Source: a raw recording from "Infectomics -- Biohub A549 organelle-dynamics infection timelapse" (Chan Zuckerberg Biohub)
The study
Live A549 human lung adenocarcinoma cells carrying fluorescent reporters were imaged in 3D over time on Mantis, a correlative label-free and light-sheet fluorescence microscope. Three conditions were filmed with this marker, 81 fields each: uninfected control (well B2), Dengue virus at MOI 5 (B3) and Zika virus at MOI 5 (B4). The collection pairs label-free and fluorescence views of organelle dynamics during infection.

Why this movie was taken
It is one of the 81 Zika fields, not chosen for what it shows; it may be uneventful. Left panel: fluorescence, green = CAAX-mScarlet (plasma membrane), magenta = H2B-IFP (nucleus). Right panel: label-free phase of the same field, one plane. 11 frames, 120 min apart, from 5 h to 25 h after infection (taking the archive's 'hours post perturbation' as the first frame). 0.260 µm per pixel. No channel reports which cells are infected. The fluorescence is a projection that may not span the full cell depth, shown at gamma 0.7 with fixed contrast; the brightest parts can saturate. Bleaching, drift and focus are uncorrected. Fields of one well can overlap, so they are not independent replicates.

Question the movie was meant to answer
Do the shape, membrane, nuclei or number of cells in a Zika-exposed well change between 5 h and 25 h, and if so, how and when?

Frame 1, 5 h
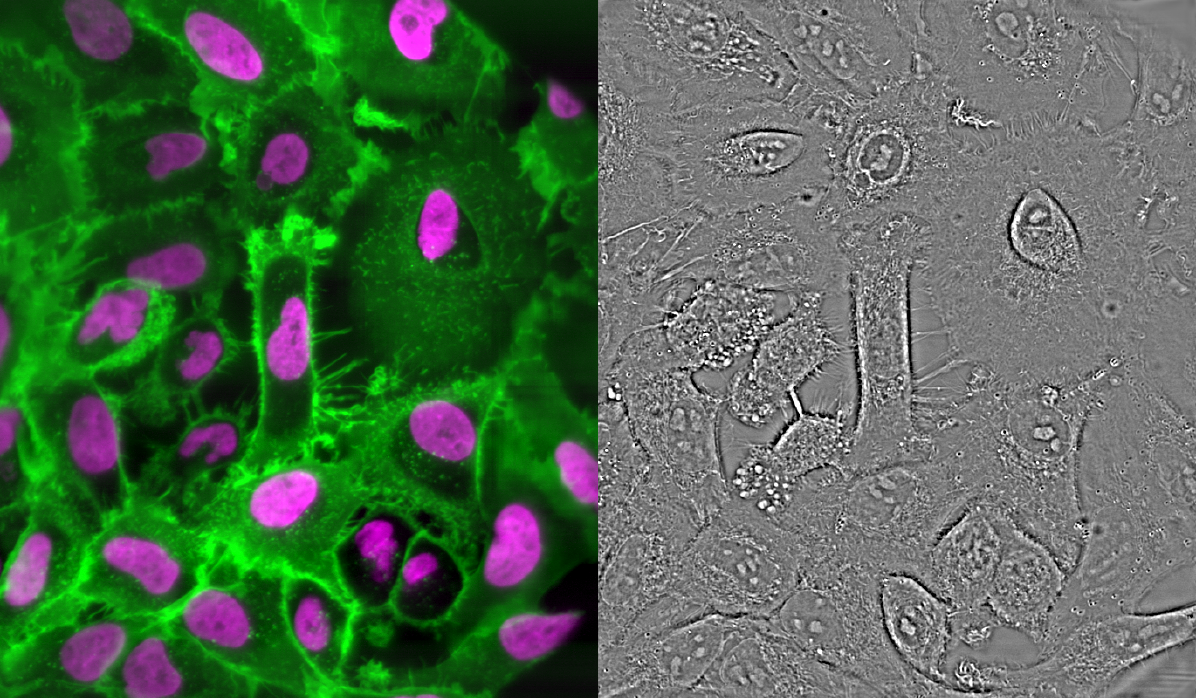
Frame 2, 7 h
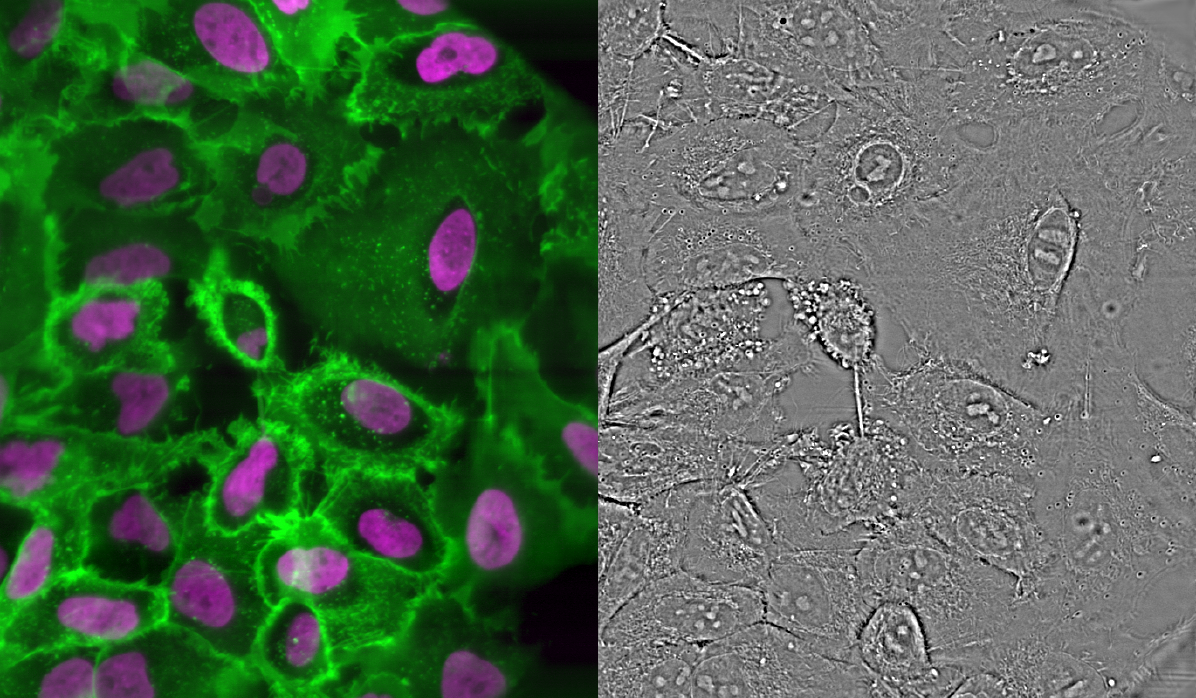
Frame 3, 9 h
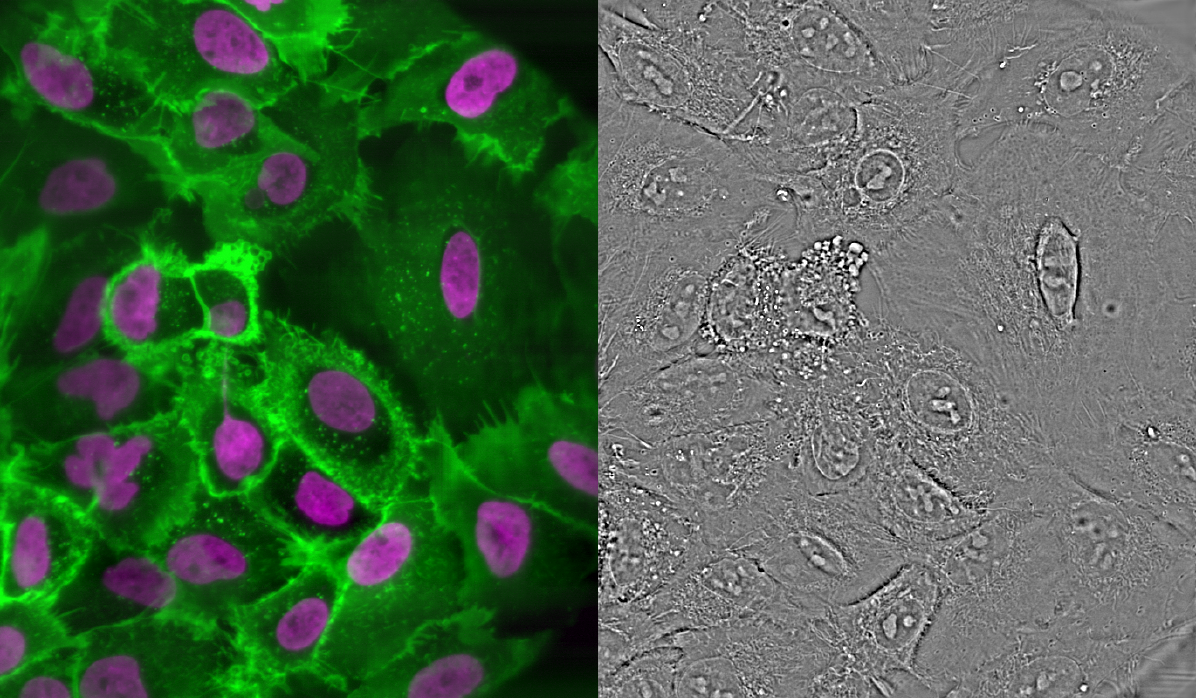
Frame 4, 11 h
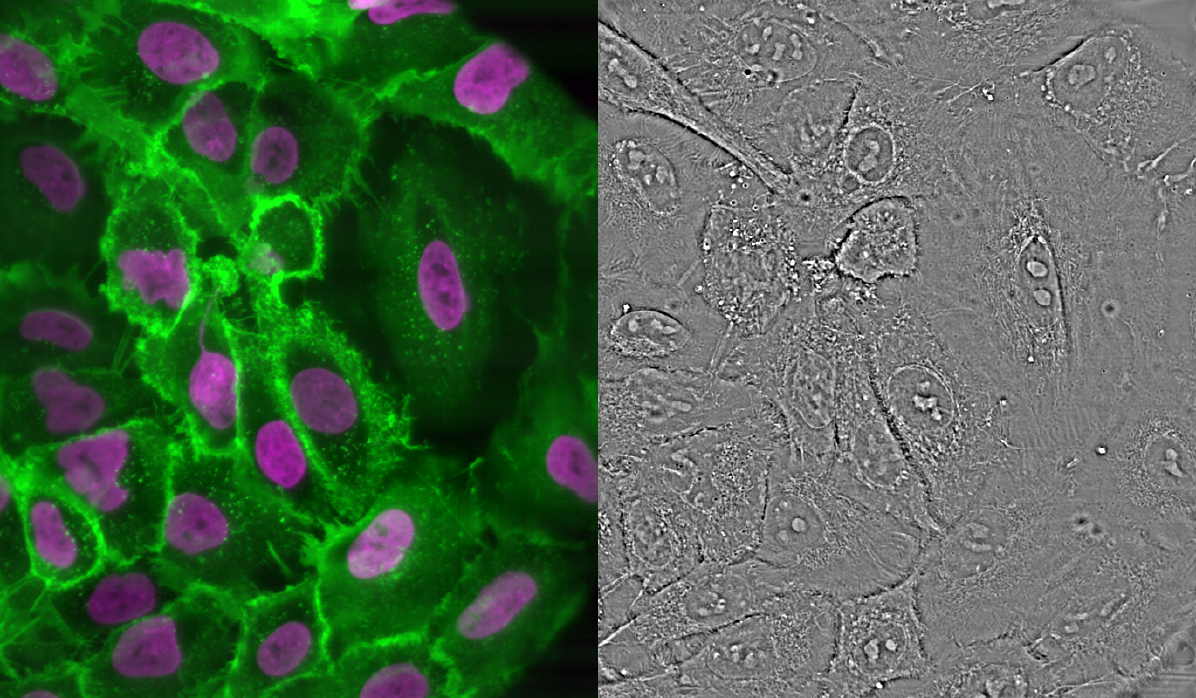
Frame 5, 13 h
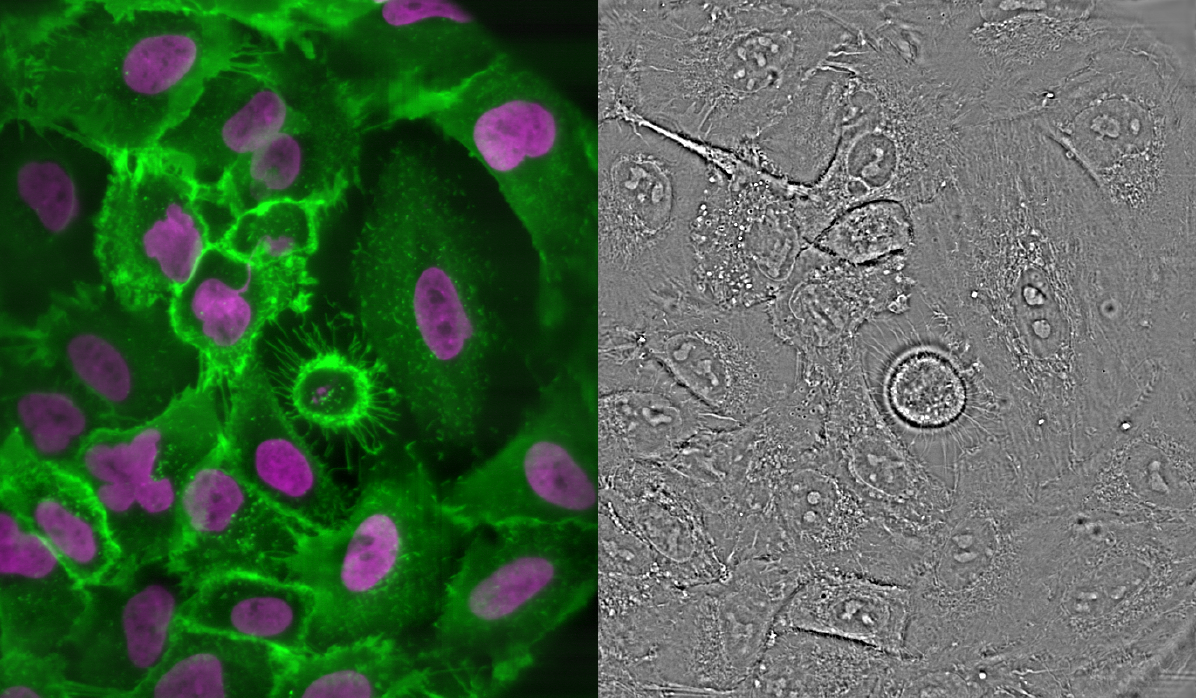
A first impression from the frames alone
One interphase cell may have torn into two unequal nucleated pieces joined by a chromatin thread. Seen: at 5 h a single strap-shaped cell with a pear-shaped nucleus lies here and no thread is visible. At 7 h a small cell with a dim nucleus lies near its former position, and a cell with a brighter pear-shaped nucleus lies below, joined to it by an H2B thread. By eye, allowing for the general leftward shift, the two notched nuclei near the gap at 5 h can be matched to other nuclei at 7 h, which leaves the strap cell as a possible source of both bridged nuclei. Earlier notes put the small nucleus at about a seventh of its partner's H2B, with the partner close to the strap cell's content. Inference: traction may have pulled the cell and its nucleus apart without mitosis. This would explain the absence of a thread at 5 h and the unequal H2B better than ordinary sister cells. Traction-driven cell splitting is known in other adherent cells. A concealed pre-existing bridge or a highly unequal division remains possible.

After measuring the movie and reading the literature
Two unequal nuclei joined by a DNA thread
In one case in one of six movies, a stretched cell seen at 5 h was probably replaced by 7 h by two unequal nucleated bodies joined by a DNA thread, which later lay inside one cell outline; whether the cell tore or divided faultily was not seen.

The test that would decide this finding, following the strap cell between 5 and 7 h in the full stack, cannot be run on these 2-h projections. The sum test that could be run does not discriminate. So tearing without mitosis is neither shown nor excluded, in 1 event, in 1 of 6 movies.

What is seen: at 5 h, one strap-shaped cell with one pear-shaped nucleus and no detectable thread. At 7 h, a small cell and a larger one lie on the same axis, joined by an H2B thread that coincides with a bright phase tether. The thread is visible in 5 frames (7-15 h), 4 of them flagged by the detector. By 17 h it is gone, leaving stubs; from 21 h both nuclei lie in one membrane outline.

What is inferred: the strap cell was the source (about 80%, a judgement). With fading of 0.71 (0.50-0.80), the pair holds 0.76 of the strap's H2B but the partner alone holds 0.68. A large nucleus at left has no secure successor, so elimination fails.

I prefer an unseen, bridged and unequal mitosis (about 45%) to tearing (about 30%). One followed division went from rounded at 13 h to a large flat nucleus at 15 h, and the 7 h pair resembles likely fresh daughters at 5 h. Against mitosis, the partner has nearly all the strap's H2B and is already large. For tearing, the neck and the upper-lobe share (21-27%, against 17-21% later) fit; against it, the small nucleus has half its partner's brightness although the two strap lobes were equally bright.

Could the projection have produced this? Not the thread, which recurs and has a phase counterpart. It could produce the unequal ratio: the rounded mitotic cell showed 16k of an earlier 202k. The small nucleus's share varies from 8 to 21%, and the pair's total rises from 261k to 345k between 19 and 21 h, so conservation fails late. A bridge or second nucleus at 5 h could also be hidden by depth.

The nearest paper opened, PMC12528419, describes bridges under tension and furrow regression; cytofission (PMC6702736) and interphase budding on stalks (PMC3206950) are also known. What remains new is one A549 case with bridge loss and rejoining. It says nothing about Zika: no infection marker, one cell, and 0 of 5 other movies.

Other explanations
1. Traction tore an interphase cell and nucleus, or pulled apart an already lobed nucleus: about 30%. For: strap (y about 240-470) and pair (about 235-530) share an axis; the nucleus has a neck, with an upper lobe of 21-27% against 17-21% for the small nucleus once spread. Against: the upper lobe is as bright as the rest at 5 h (136 against 133), but the small nucleus has about half its partner's brightness at 7 h (50 against 101) and 0.62 of it at 19 h; teardrop shape also follows from bridge tension; no force, lamin or cell-cycle readout. Needed tests (minute-scale imaging, full stack, myosin inhibition) cannot be run on this file.

2. Different ancestor for the small nucleus, for example notched nucleus 13 at (200,355): about 15%. For: the partner alone fits fading; small-nucleus brightness (50) equals the faded notched nucleus (about 52); large nucleus 14 at (93,435) has no secure 7 h match, so elimination fails. Against: no H2B link from strap to notched nucleus at 5 h; the notched pair matches two other nuclei with ratios 0.99 and 1.02, although these lie above the 0.50-0.80 fading range and so need unfolding or flattening to be explained.

3. Pre-existing bridge or second nucleus hidden at 5 h by overlap or depth: about 7%. Cannot be tested without the stack.

4. Artefact of display or projection making the thread: about 3%. Five successive frames and the phase tether argue against it.

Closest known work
Nearest opened: PMC12528419 (passages read). Chromatin bridges put daughter nuclei under tension and distort them; bridges can break while the canal stays intact, and furrow regression is discussed. Same: thread, distorted nuclei. Differs: HeLa and other lines, mitotic origin known. Left as new: only one A549 case with bridge loss followed by rejoining, origin unseen.

PMC6702736 (opened): fibroblast daughters with failed abscission separate by traction (cytofission) or regress to binucleate cells. Differs: mitotic origin known; no H2B thread in the passages read.

PMC8160109 (opened): review; actomyosin force breaks bridges, and failed bridge handling gives binucleate cells.

PMC3206950 (opened): interphase nuclear buds on a chromatin stalk inside large blebs. Differs: blebs in weakly attached cells, not a spread second cell.

PMC11394378 (opened): commentary on amitotic budding from polyploid giant cells.

PMC5180086 (abstract only): Zika and mitotic abnormalities in neural progenitors, not A549.

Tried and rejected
H2B sum test: consistent at 7 h but cannot separate 'torn' from 'partner is the whole nucleus', and not conserved at 21-25 h.
Matching by elimination: not unique; edge nuclei, nucleus 14 and one of two dark cells at lower right lack secure matches.
H2B in the 5 h tether between notched cells: none found.
Entosis as the ending: no CAAX ring around the small nucleus; the projection cannot exclude one lying flat above or below.
Watershed split of the final two-lobed nucleus: failed, no ratio claimed.
Thread search elsewhere: 0 of 5 movies.
Not run: full-stack tracking, faster imaging, lamin or cell-cycle marker, myosin inhibition. The data supplied do not allow them, and no tool calls remain.

